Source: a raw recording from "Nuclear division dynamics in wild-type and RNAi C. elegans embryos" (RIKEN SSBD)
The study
A collection of 3D time-lapse recordings of early C. elegans embryos, either wild type or with one gene silenced by RNAi, made to measure the dynamics of nuclear division. No paper accompanies the record.

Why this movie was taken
It is one of the wild-type (N2) recordings, with no gene silenced; the record mentions no other treatment. Imaging is label-free DIC, so there is no fluorescent marker and grey levels show optical relief, not the amount of any molecule. The six panels (three across, two down) are six focal planes of the same embryo at the same time, 3.5 µm apart, in reading order; a nucleus can pass from one panel to the next. Which side of the embryo comes first is not stated, and anterior is not marked. Scale 0.158 µm per pixel; no scale bar or clock is printed. There are 180 frames, 40 s apart, from 0 to 119.3 min; time 0 is the start of recording, and time since fertilisation is not recorded. Frames were shrunk and each divided by its median brightness, so overall brightness cannot be compared over time. Fourteen frames are missing and appear black; these are gaps in this copy, not events. The recording was not chosen for what it shows and may be uneventful.

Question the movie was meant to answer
When and where do nuclei divide in an unperturbed early embryo, and how do they move and change in number over the recording?

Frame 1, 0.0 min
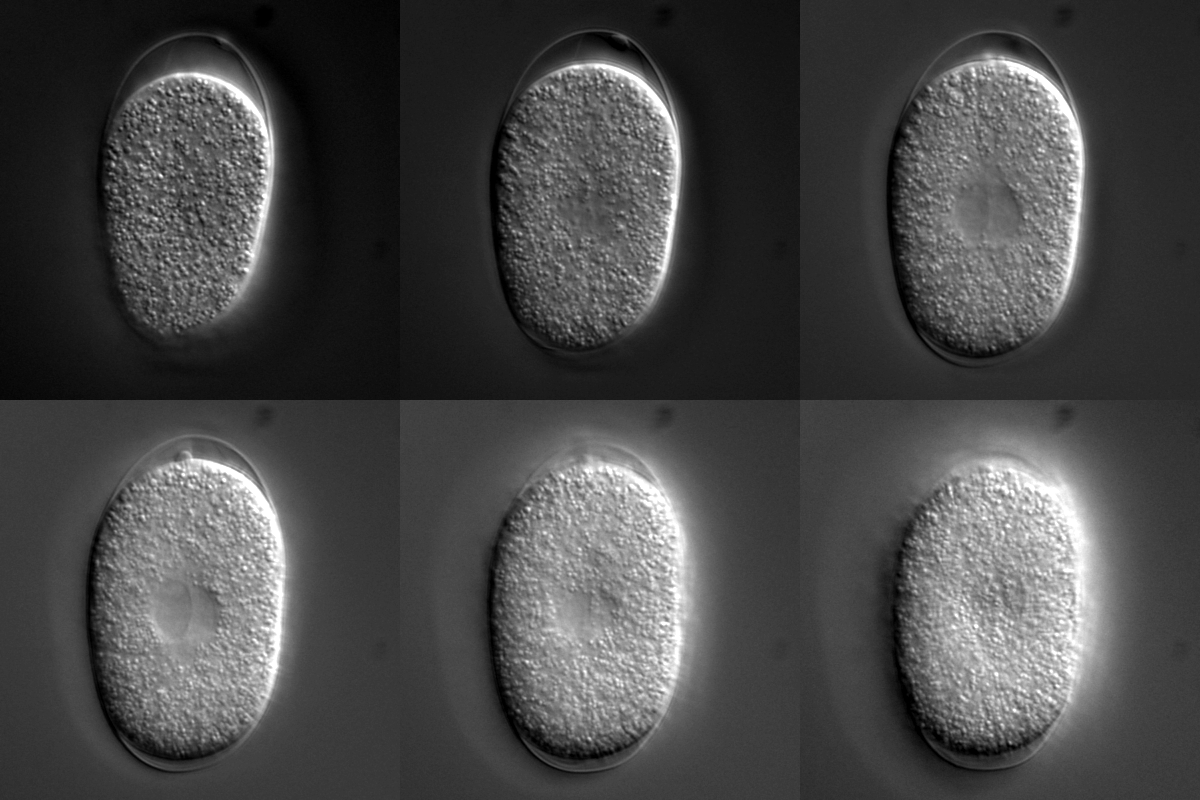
This is a *C. elegans* zygote, a single cell inside its eggshell. Its cytoplasm is packed with yolk granules and other organelles that give strong DIC relief, while nuclei exclude them and appear as smooth clearings. From other work, the sperm brings in the centrosomes and sets the posterior pole, and PAR proteins then polarise the cortex. The maternal pronucleus travels along microtubules to meet the paternal one, and dynein pulls the joined pair to the cell centre while turning it so the centrosomes lie on the long axis. Unequal cortical pulling later shifts the spindle posteriorly, giving a larger AB and a smaller P1. With no gene silenced, this recording provides the normal timing and positions of the divisions.

Here the pronuclei have already met and sit near mid-cell, as one clearing split by a thin line in the two middle planes. That line, where their envelopes abut, runs roughly along the long axis. Because centrosomes normally sit at the ends of this interface, centration and rotation are probably nearly complete; the asters themselves are not clear. The envelopes still look intact, so the zygote is probably in late prophase, shortly before breakdown. A small body in the wider gap under the eggshell is probably a polar body, tentatively marking that end as anterior.

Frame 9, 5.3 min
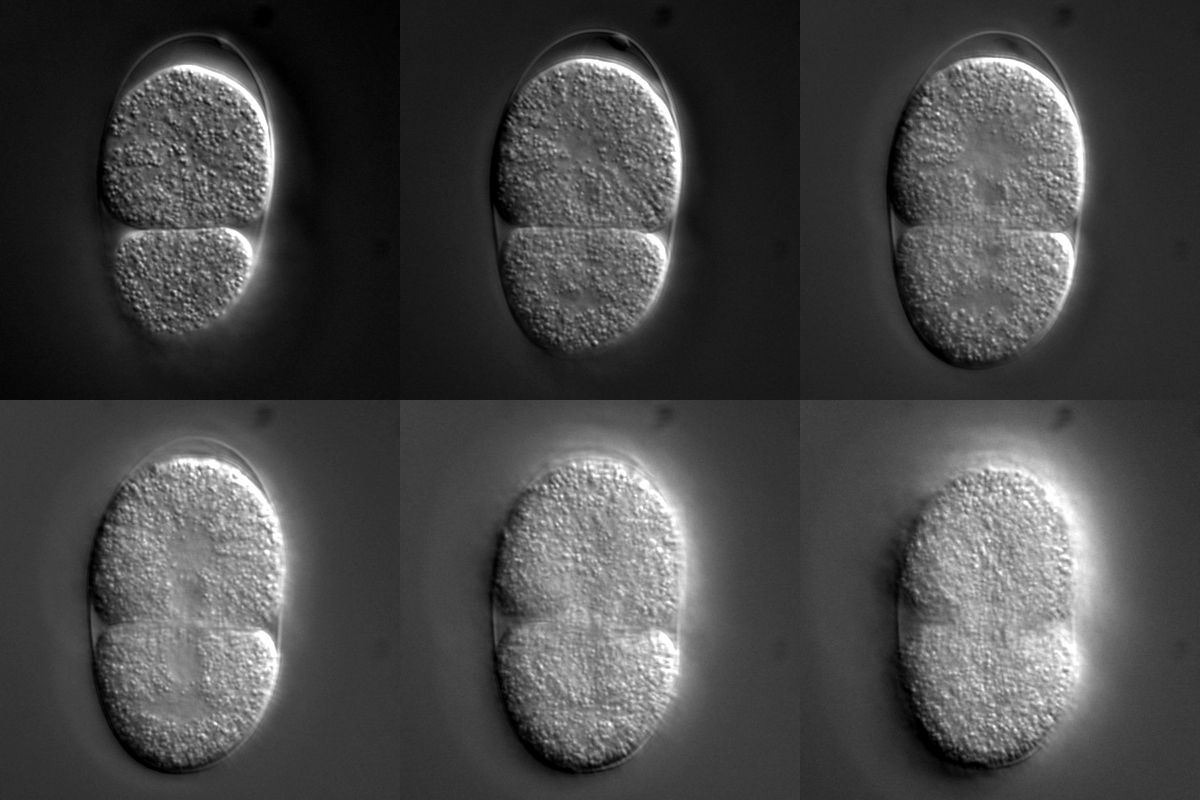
The zygote has completed its first mitosis and is finishing an unequal cytokinesis. The pronuclei are still visible at 0.7 min but their clearing has gone by 2.0 min, so the envelopes broke down between these times, supporting the late-prophase reading. A smooth band free of granules then lies along the long axis, where the spindle probably is. A furrow indents the cortex by 3.3 min, is deep by 4.7 min, and now a boundary crosses most planes, though the midbody region may still be open.

The furrow lies off-centre, leaving a larger cell, AB, at the polar-body end and a smaller P1. This supports that end being anterior, and fits posterior spindle displacement by stronger cortical pulling. Actomyosin contraction presumably drives the ingression.

In AB, granules line up radially around a smooth central area, marking a large aster. P1's clearing is flattened across the axis, as expected when cortical pulling spreads the posterior centrosome in telophase. Small clearings nearer the furrow are probably the reforming nuclei.

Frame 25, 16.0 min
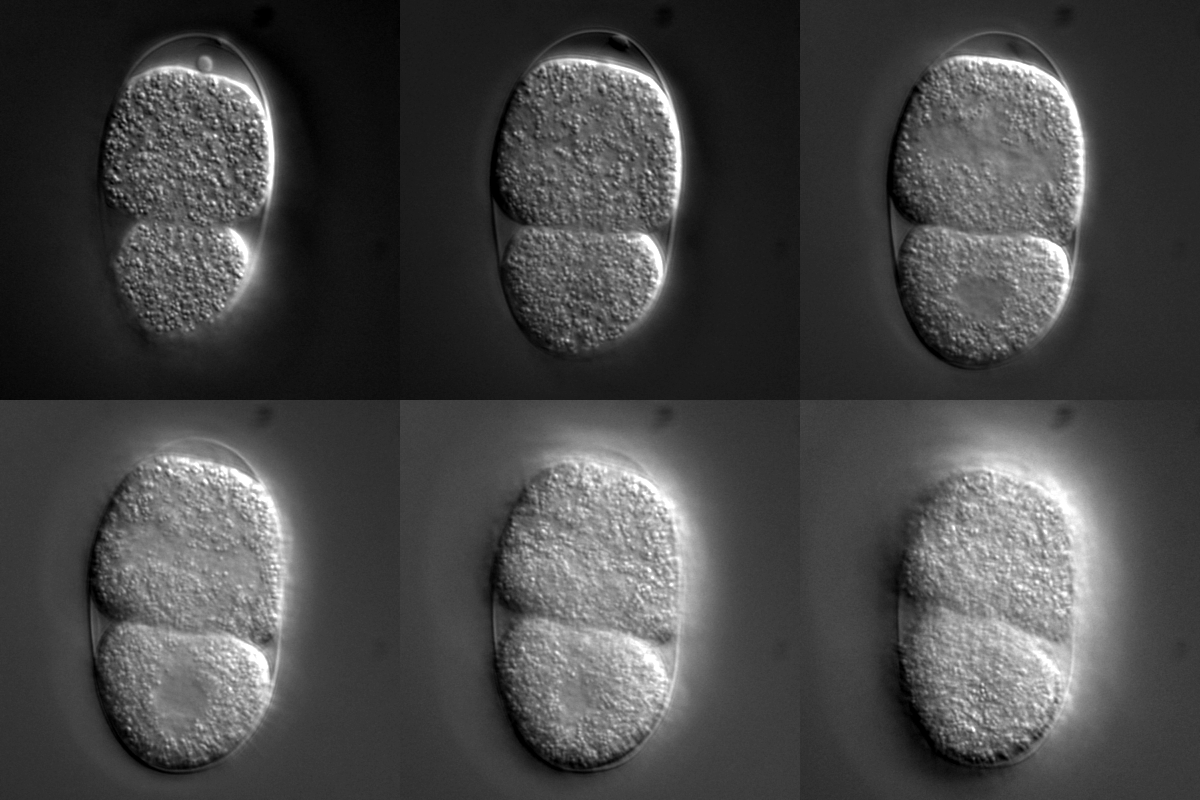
AB has run ahead of P1 into the second mitosis. By 7.3 min each cell holds a smooth reformed nucleus, confirming that the small clearings near the furrow were daughter nuclei. Both nuclei enlarge, probably by nuclear import and membrane growth, and AB's moves away from the new boundary to the cell centre by 12.7 min. By 14.0 min AB's nuclear outline is lost while P1's is still sharp, so AB's envelope broke down first. P1's nuclear margin has now become ragged, suggesting breakdown is starting.

In other work, more PLK-1 and CDC-25 activity in AB, and stronger checkpoint delay in P1, explain this asynchrony.

AB now has a broad granule-poor band across the long axis, probably its transverse spindle in late metaphase or anaphase. AB has flattened anteriorly and its boundary with P1 tilts, perhaps because the elongating spindle is beginning to skew. No AB furrow is clear yet. P1's nucleus has shifted slightly anteriorly, compatible with centrosome–nucleus centration and rotation, but its centrosomes cannot be resolved.

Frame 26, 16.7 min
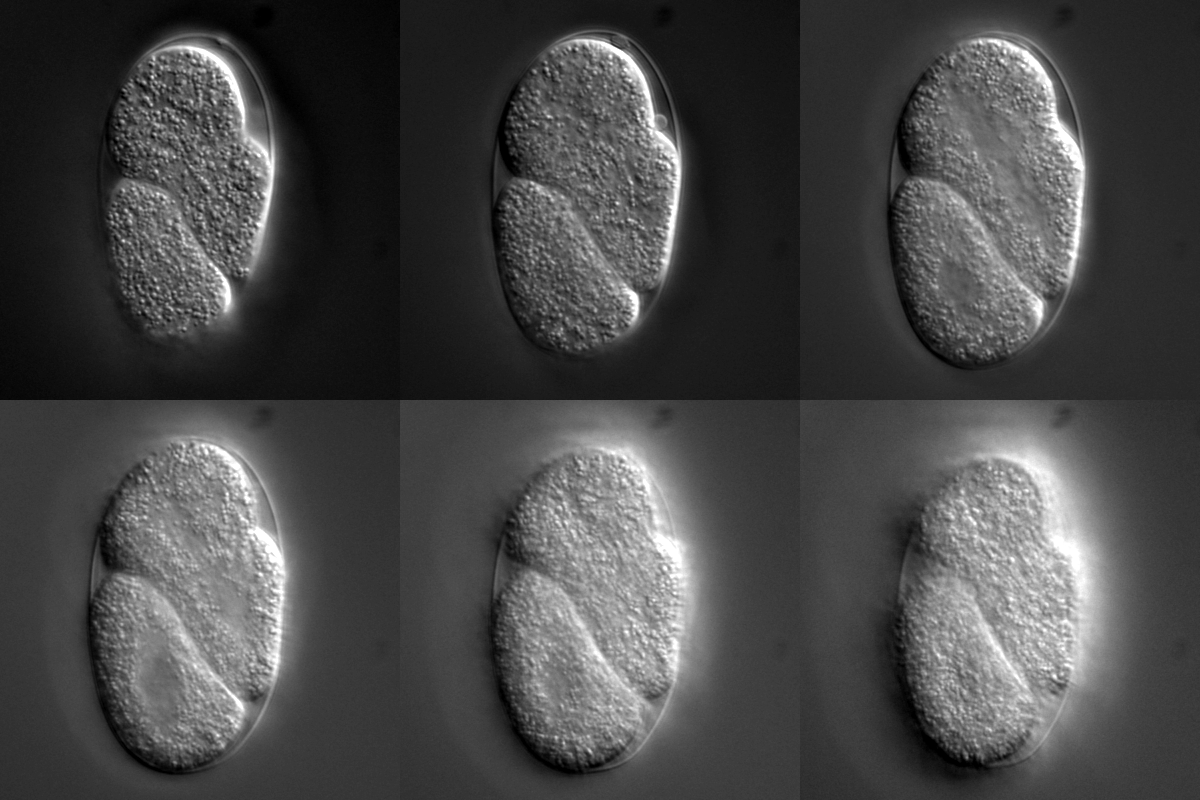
AB has entered anaphase and its spindle has skewed sharply, tipping the embryo toward the rhomboid arrangement that sets its dorsal–ventral axis. Within 40 s the granule-poor spindle band has swung from transverse to diagonal. One end of AB now reaches posteriorly along one side of the shell, while the other fills the anterior end. This supports the earlier suggestion that the tilted boundary marked the start of skewing. The spindle is probably elongating into a space too narrow for it, so the rigid shell deflects its poles; cortical actomyosin flows may also help turn AB.

A notch now indents AB's outer surface, probably the start of its furrow. The polar body has moved from the anterior end into this notch, as expected if it is carried on AB's turning surface. In normal development the posterior daughter, ABp, marks dorsal.

AB's advance has squeezed P1 toward the opposite side. P1's clearing has elongated and its edge is blurred, consistent with ongoing envelope breakdown, but P1 has no furrow.

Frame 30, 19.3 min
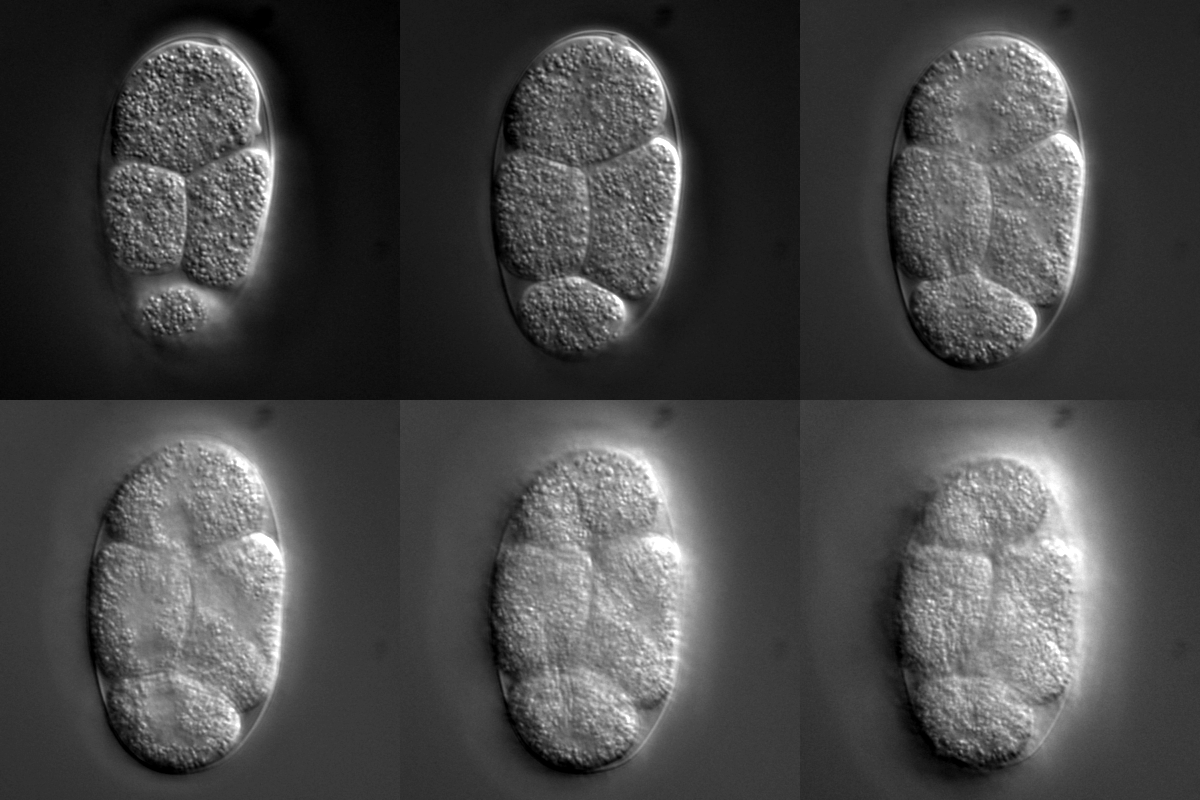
The embryo has completed its second round of division and now has four cells in the rhomboid arrangement, so the skewing of AB's spindle has become a difference in cell position. A boundary crosses AB in the nearest plane at 17.3 min but is missing there at 18.0 min and returns from 18.7 min; a small shift in depth relative to an incomplete furrow could explain this, so closure at 17.3 min is not secure. By 19.3 min a boundary separates anterior ABa from ABp in most planes. P1 follows: a granule-poor band, probably its anaphase spindle, lies roughly along the long axis at 18.0 min, a deep furrow forms by 18.7 min, and larger EMS and smaller P2 are separated in most planes by 19.3 min. This axial division supports the earlier suggestion of centrosome–nucleus rotation. Fine creases entering the P1 furrow probably mark compressed cortex.

ABp lies on the side where the polar body sat, with EMS opposite, identifying dorsal and ventral. P2 touches ABp and EMS but not ABa; in other work, it sends APX-1 to ABp's Notch receptor GLP-1 and Wnt to EMS. Flattened clearings in the daughters fit telophase, but re-formed nuclei are not yet clear.

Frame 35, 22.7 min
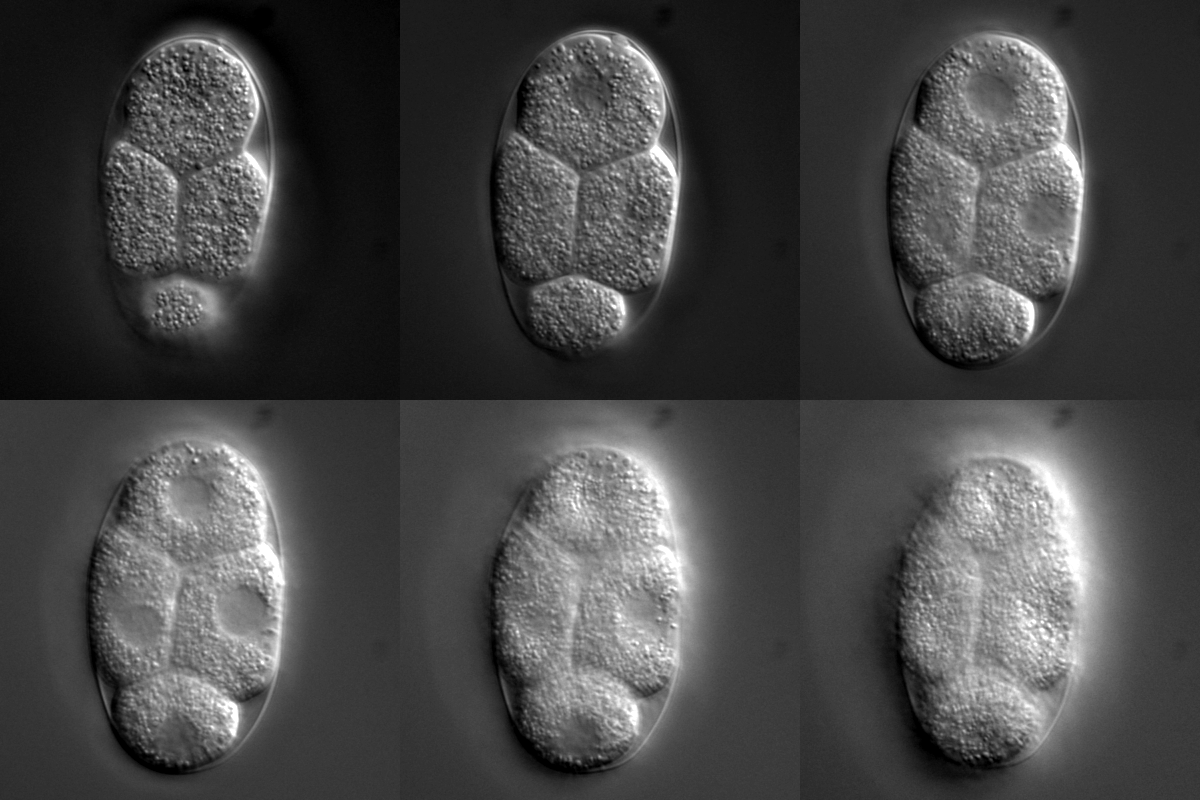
All four cells have returned to interphase, and their nuclei are reforming and growing. A rounded clearing is evident in ABa by 20.0 min. ABp's is broad and oval at 20.7 min, and both have sharp margins by 22.7 min. EMS's nucleus is smaller and fainter, and P2's is only a vague clearing in the deeper planes. This order fits AB's earlier mitosis, although nuclear size and depth also affect visibility. Growth probably reflects nuclear import and membrane addition as chromatin decondenses. ABp's nucleus still lies near the dorsal surface and EMS's lies toward P2, so neither is centred.

The cells have also settled against one another. EMS extends anteriorly along the ventral shell, its curved boundary with ABp straightens, and ABa wedges between them in a Y-shaped junction. The creases around the recent furrows fade. Probably cortical tension is evening out after cytokinesis while adhesion reshapes the contacts. P2 still touches both ABp and EMS, keeping both signalling contacts available.

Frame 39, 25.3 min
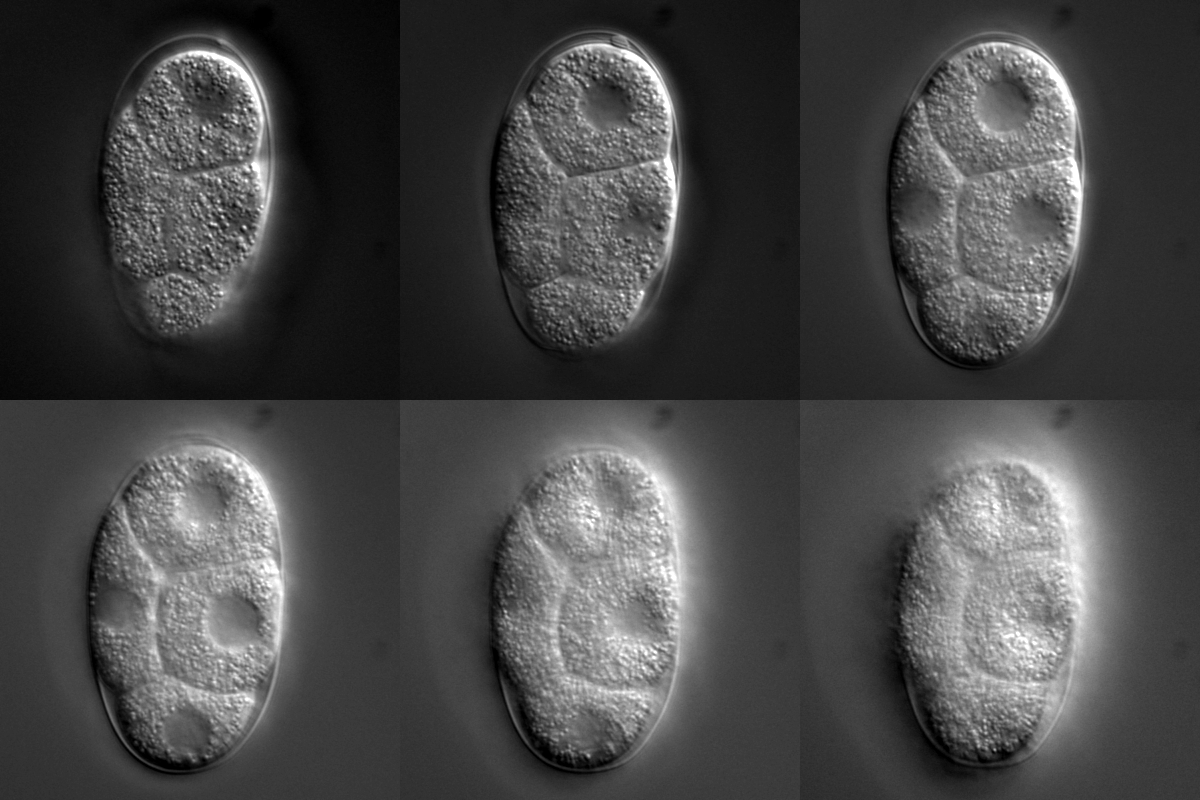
All four cells are still in interphase, and P2 has caught up far enough to show a distinct nucleus. Its vague clearing becomes a round, sharp-edged nucleus by 24.0–24.7 min, and EMS's is also clearer; ABa and ABp keep large, intact nuclei, so none has reached envelope breakdown. P2's late nuclear growth fits P1's later mitosis. ABp's nucleus edges inward, compatible with microtubule-based centring, while EMS's shifts anteriorly and toward its ventral surface.

The cells keep packing more tightly. EMS pushes further anteriorly along the ventral shell, displacing ABa dorsally, and ABp bulges into EMS and flattens against P2, closing much of the dorsal gap between them. Probably falling cortical tension and cadherin-based adhesion broaden these contacts. ABa's nucleus now reaches the nearest plane, while the EMS–ABp boundary fades there but sharpens in deeper planes. That suggests the contact is tilting, perhaps as the cells roll slightly about the long axis inside the shell.

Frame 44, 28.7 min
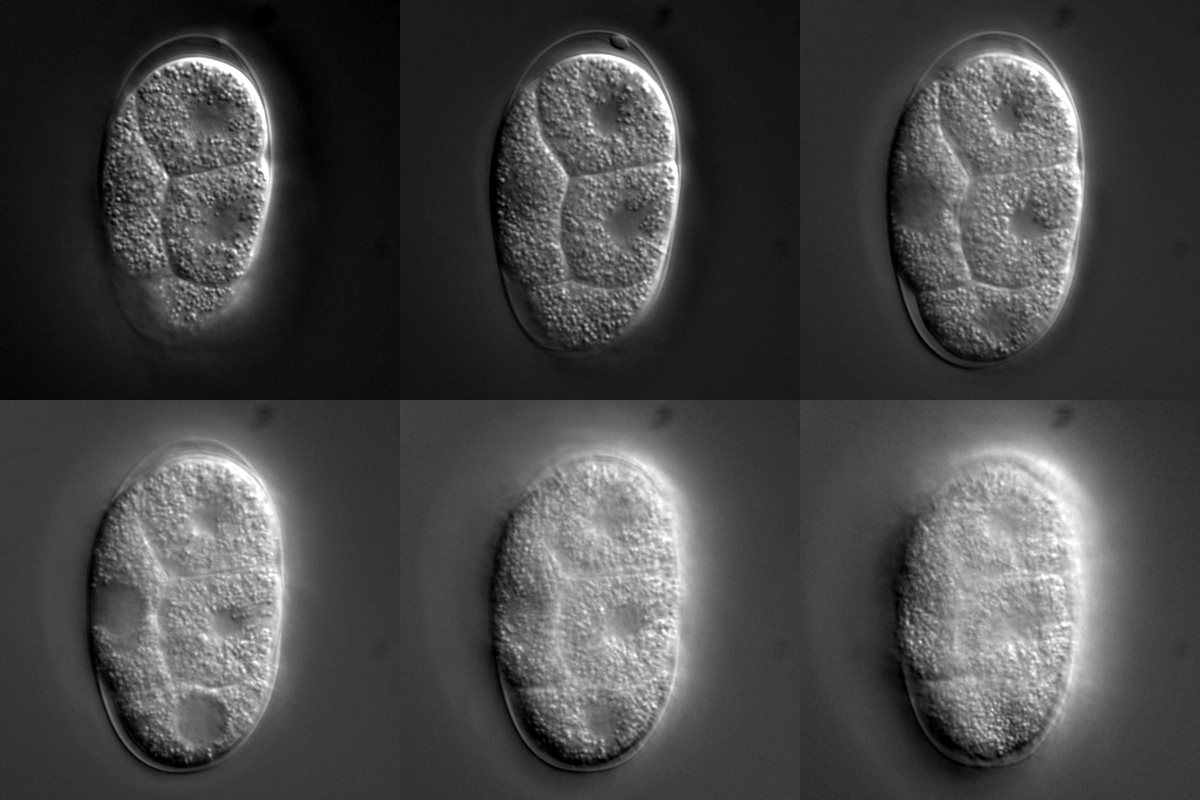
ABa and ABp have entered the third mitosis almost together, ahead of EMS and P2. Their large, sharp-edged nuclei are still present at 26.0 min, lose their margins over 26.7–27.3 min, and by 28.0 min have given way to small, ragged clearings, so both envelopes have broken down and granules have moved into the former nuclear space. These small clearings now recur at similar positions through most focal planes, as expected if each spindle lies along the viewing axis, probably left–right, and is seen end-on. The poles are unresolved and neither cell has a furrow.

EMS keeps a broad clearing against its ventral surface, and P2's nucleus has enlarged into a sharp circle; both are probably still before breakdown, consistent with the AB-first timing.

EMS remains extended anteriorly while an anterior gap opens under the shell, perhaps as ABa rounds for mitosis. The EMS–AB boundary abruptly sharpens in the nearest planes and blurs in the deepest at 28.7 min, so the earlier suggestion of steady rolling looks doubtful; a focus shift could contribute.

